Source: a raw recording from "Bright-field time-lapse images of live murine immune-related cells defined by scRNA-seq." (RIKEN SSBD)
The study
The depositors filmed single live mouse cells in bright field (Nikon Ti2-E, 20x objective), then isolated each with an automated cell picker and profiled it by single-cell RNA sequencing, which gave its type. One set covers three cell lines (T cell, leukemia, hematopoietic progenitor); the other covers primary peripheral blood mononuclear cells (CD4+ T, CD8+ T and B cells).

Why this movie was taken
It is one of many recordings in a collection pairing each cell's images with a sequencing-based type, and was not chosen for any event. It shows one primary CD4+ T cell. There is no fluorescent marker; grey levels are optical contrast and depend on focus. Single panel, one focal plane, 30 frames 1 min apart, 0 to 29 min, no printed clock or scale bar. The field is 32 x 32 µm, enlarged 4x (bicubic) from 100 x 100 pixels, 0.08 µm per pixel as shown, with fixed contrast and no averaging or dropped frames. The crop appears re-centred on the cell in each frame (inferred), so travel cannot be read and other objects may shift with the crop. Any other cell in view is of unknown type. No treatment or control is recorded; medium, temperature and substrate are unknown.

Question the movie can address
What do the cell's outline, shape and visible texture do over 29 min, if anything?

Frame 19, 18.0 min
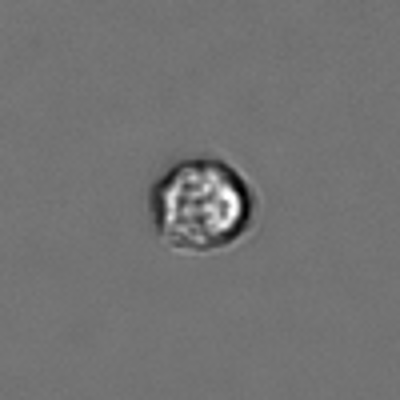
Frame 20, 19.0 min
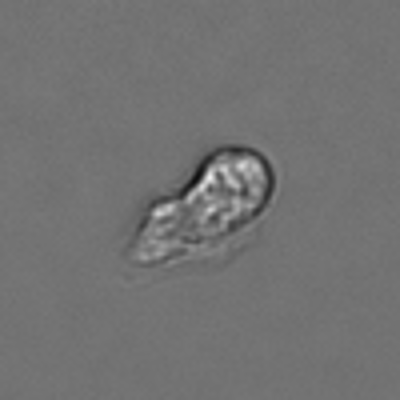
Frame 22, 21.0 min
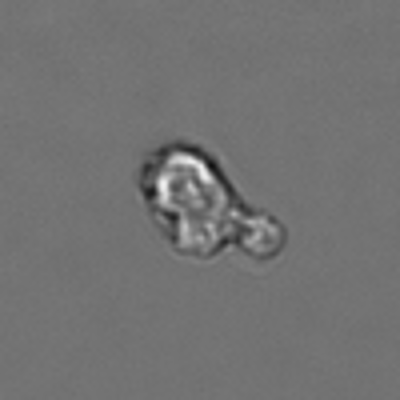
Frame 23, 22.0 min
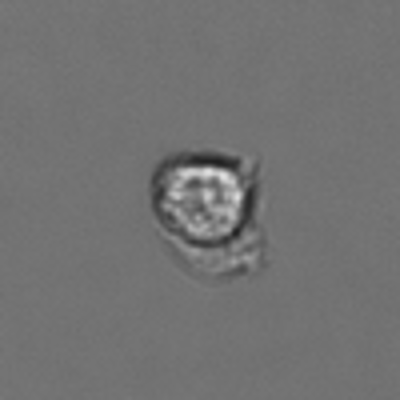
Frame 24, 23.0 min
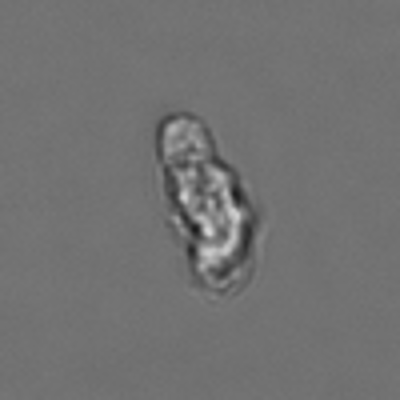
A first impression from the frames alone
The cell body appears to move back past an appendage that stays in place. In the only backward displacement the notes report, a faint appendage on one side is replaced within a minute by a rounded knob on the opposite side. In background coordinates the two lie within about 2.5 µm of each other. The appendage may have adhered while the body swung past it, which would make front and rear a matter of position and not of built-in polarity. Older descriptions of crawling lymphocytes include constrictions that stay put on the substrate while the cell moves through them, and this could be a related case. It is one event with a one-minute gap, and the knob could be a new bleb.

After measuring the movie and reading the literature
A backward lurch; a fixed foot is unproven
In 1 of 29 one-minute steps an immune cell lurched about 8 µm backwards, and a limb seen before and a knob seen after lay about 2-3.5 µm apart, but ordinary forward steps give the same closeness, so nothing shows that one limb stayed stuck.

The decisive test, whether the appendage adhered or became the knob, cannot be run on one bright-field frame per minute. What follows is about position only, from one event in one CD4+ T cell.

The pictures are as described: a faint appendage on the left at 20 min, a rounded knob on the right at 21 min. A weak background pattern lets the frames be registered although the crop follows the cell. Between these frames the cell moved 7.9 µm up and left, the same in four background regions and consistent with neighbouring frames to within 1 px. Crop re-centring alone does not explain this; a single stage error is not fully excluded. It is the only backward step of 29.

Appendage and knob lie 2.2 µm apart by hand placement and 3.2-3.5 µm by automatic outline, about one knob width. The appendage site falls inside the next outline.

That closeness does not show fixity. The step is about 70% of the cell's length, so old front and new rear must come near each other. Among 19 steps with lobes in both frames, 3 have lobes within 3.5 µm on opposite sides; the other two are ordinary forward steps, one at 1.0 µm. Front-to-next-rear distance over 28 steps has median 2.7 µm, this one 2.2 µm. Against my reading, 3 of 19 is not the rule, the cap comparison shifts with cap size (this step is farther than the median at 5 and 10%, closer at 15 and 25%), and lobes in random directions would coincide only 3.6% of the time. At 22 min both sites lie 2-3 µm outside the cell and look like background, so nothing visible stayed. A brief hold remains possible, and progress over those two minutes was slow.

The best account, inferred, is a brief reversal: a protrusion leads, the body follows, and the trailing part forms a tail-like knob. An unrelated bleb and an adhered appendage remain possible.

A caution: near-round cells in two other movies move the same way, one nearly as fast. Flow, slope or drift may add to this cell's forward travel (inferred), so front and rear should not be read from displacement alone.

None of five other movies offered a testable repeat. The record does not mention the event, and its paper was not found. Direction changes and transient uropod anchoring in T cells are reviewed in PMC2276041, bleb-driven turning in PMC2808253, and reversals of neutrophil-like cells in PMC8595366. Beyond these, only one unproven event is left. Filming every 1-2 s with a contact-sensitive method would decide it.

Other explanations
1. Appendage adhered while the body passed it (about 15%). For: separation about one knob width; the f21 appendage site lies inside the f22 outline; two-minute progress over f21→23 was only (18,3) px against a mean of (36,9) per minute, as if held back. Against: the same closeness occurs in two forward steps; texture and outline differ; no visible remnant in f23. A brief hold released before f23 is not excluded.
2. New bleb or new front unrelated to the appendage (about 20%). For: smooth, round, necked; it points roughly towards the next step, (27,26) px. Against: it also lies where a tail would. No test here separates the two.
3. Stage or crop error (about 5%). Re-centring of the crop does not by itself produce the shift, because it was measured from the background and agrees in four regions. A one-frame stage error would matter if the pattern belongs to the camera; cross-movie matching could not decide that. It would not explain the shape change.
Caution on all: near-round cells in plate8_81 and 8_80 move the same way (mean dy,dx 32.2,8.9 and 16.6,3.8 px/min) as this cell (35.8,9.1), so flow, slope or drift may supply part of its forward travel (inferred). 'Front' and 'rear' are defined here by displacement only.

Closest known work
Nearest opened: PMC2276041 (passages only), review of T cell migration in 3-D matrix. Same: rapid direction oscillation, hand-mirror shape, uropod 3-5 µm long and up to 3 µm wide that transiently anchors the cell to fibres, constriction rings at narrow pores (there for neutrophils). Differs: mostly 3-D collagen; no body passing a fixed appendage in the passages read.
PMC2808253 (opened, passages). Same: T cells turning often by blebs when the uropod is unstable; long tails staying attached while the body moves on. Differs: drug-treated T cell line.
PMC8595366 (opened, passages). Same: leukocyte reversal, easier in weakly polarised cells. Differs: neutrophil-like HL60 cells in channels, light-driven.
PMC2928276 (opened, passages). Same: T cells with several lamellipodia and no uropod. Differs: T cell receptor activation.
PMC6527389 (not opened; abstract): CD4 T cells move upstream under flow on ICAM-1. Differs: flow is not established here.
Left as new: only this single unproven event. The older stationary-constriction lymphocyte papers were not found, so that comparison is untested.

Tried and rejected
Registering with gaps of 2-3 frames for every pair: most fail for lack of overlap.
Matching background mosaics between movies to tell camera from dish pattern: peaks no better than runners-up, uninformative.
The random-direction null (3.6%) as proof of fixity: not accepted, because lobes lie along the axis of movement in many frames; the alternative null assumes that axis.
One small disc radius for finding appendages missed both structures; radius 8 finds both but finds no usable pairs in the other movies.
Front/rear caps as a stand-in for lobes: the rank of this step changes with cap size, so no weight is put on the 15% value alone.

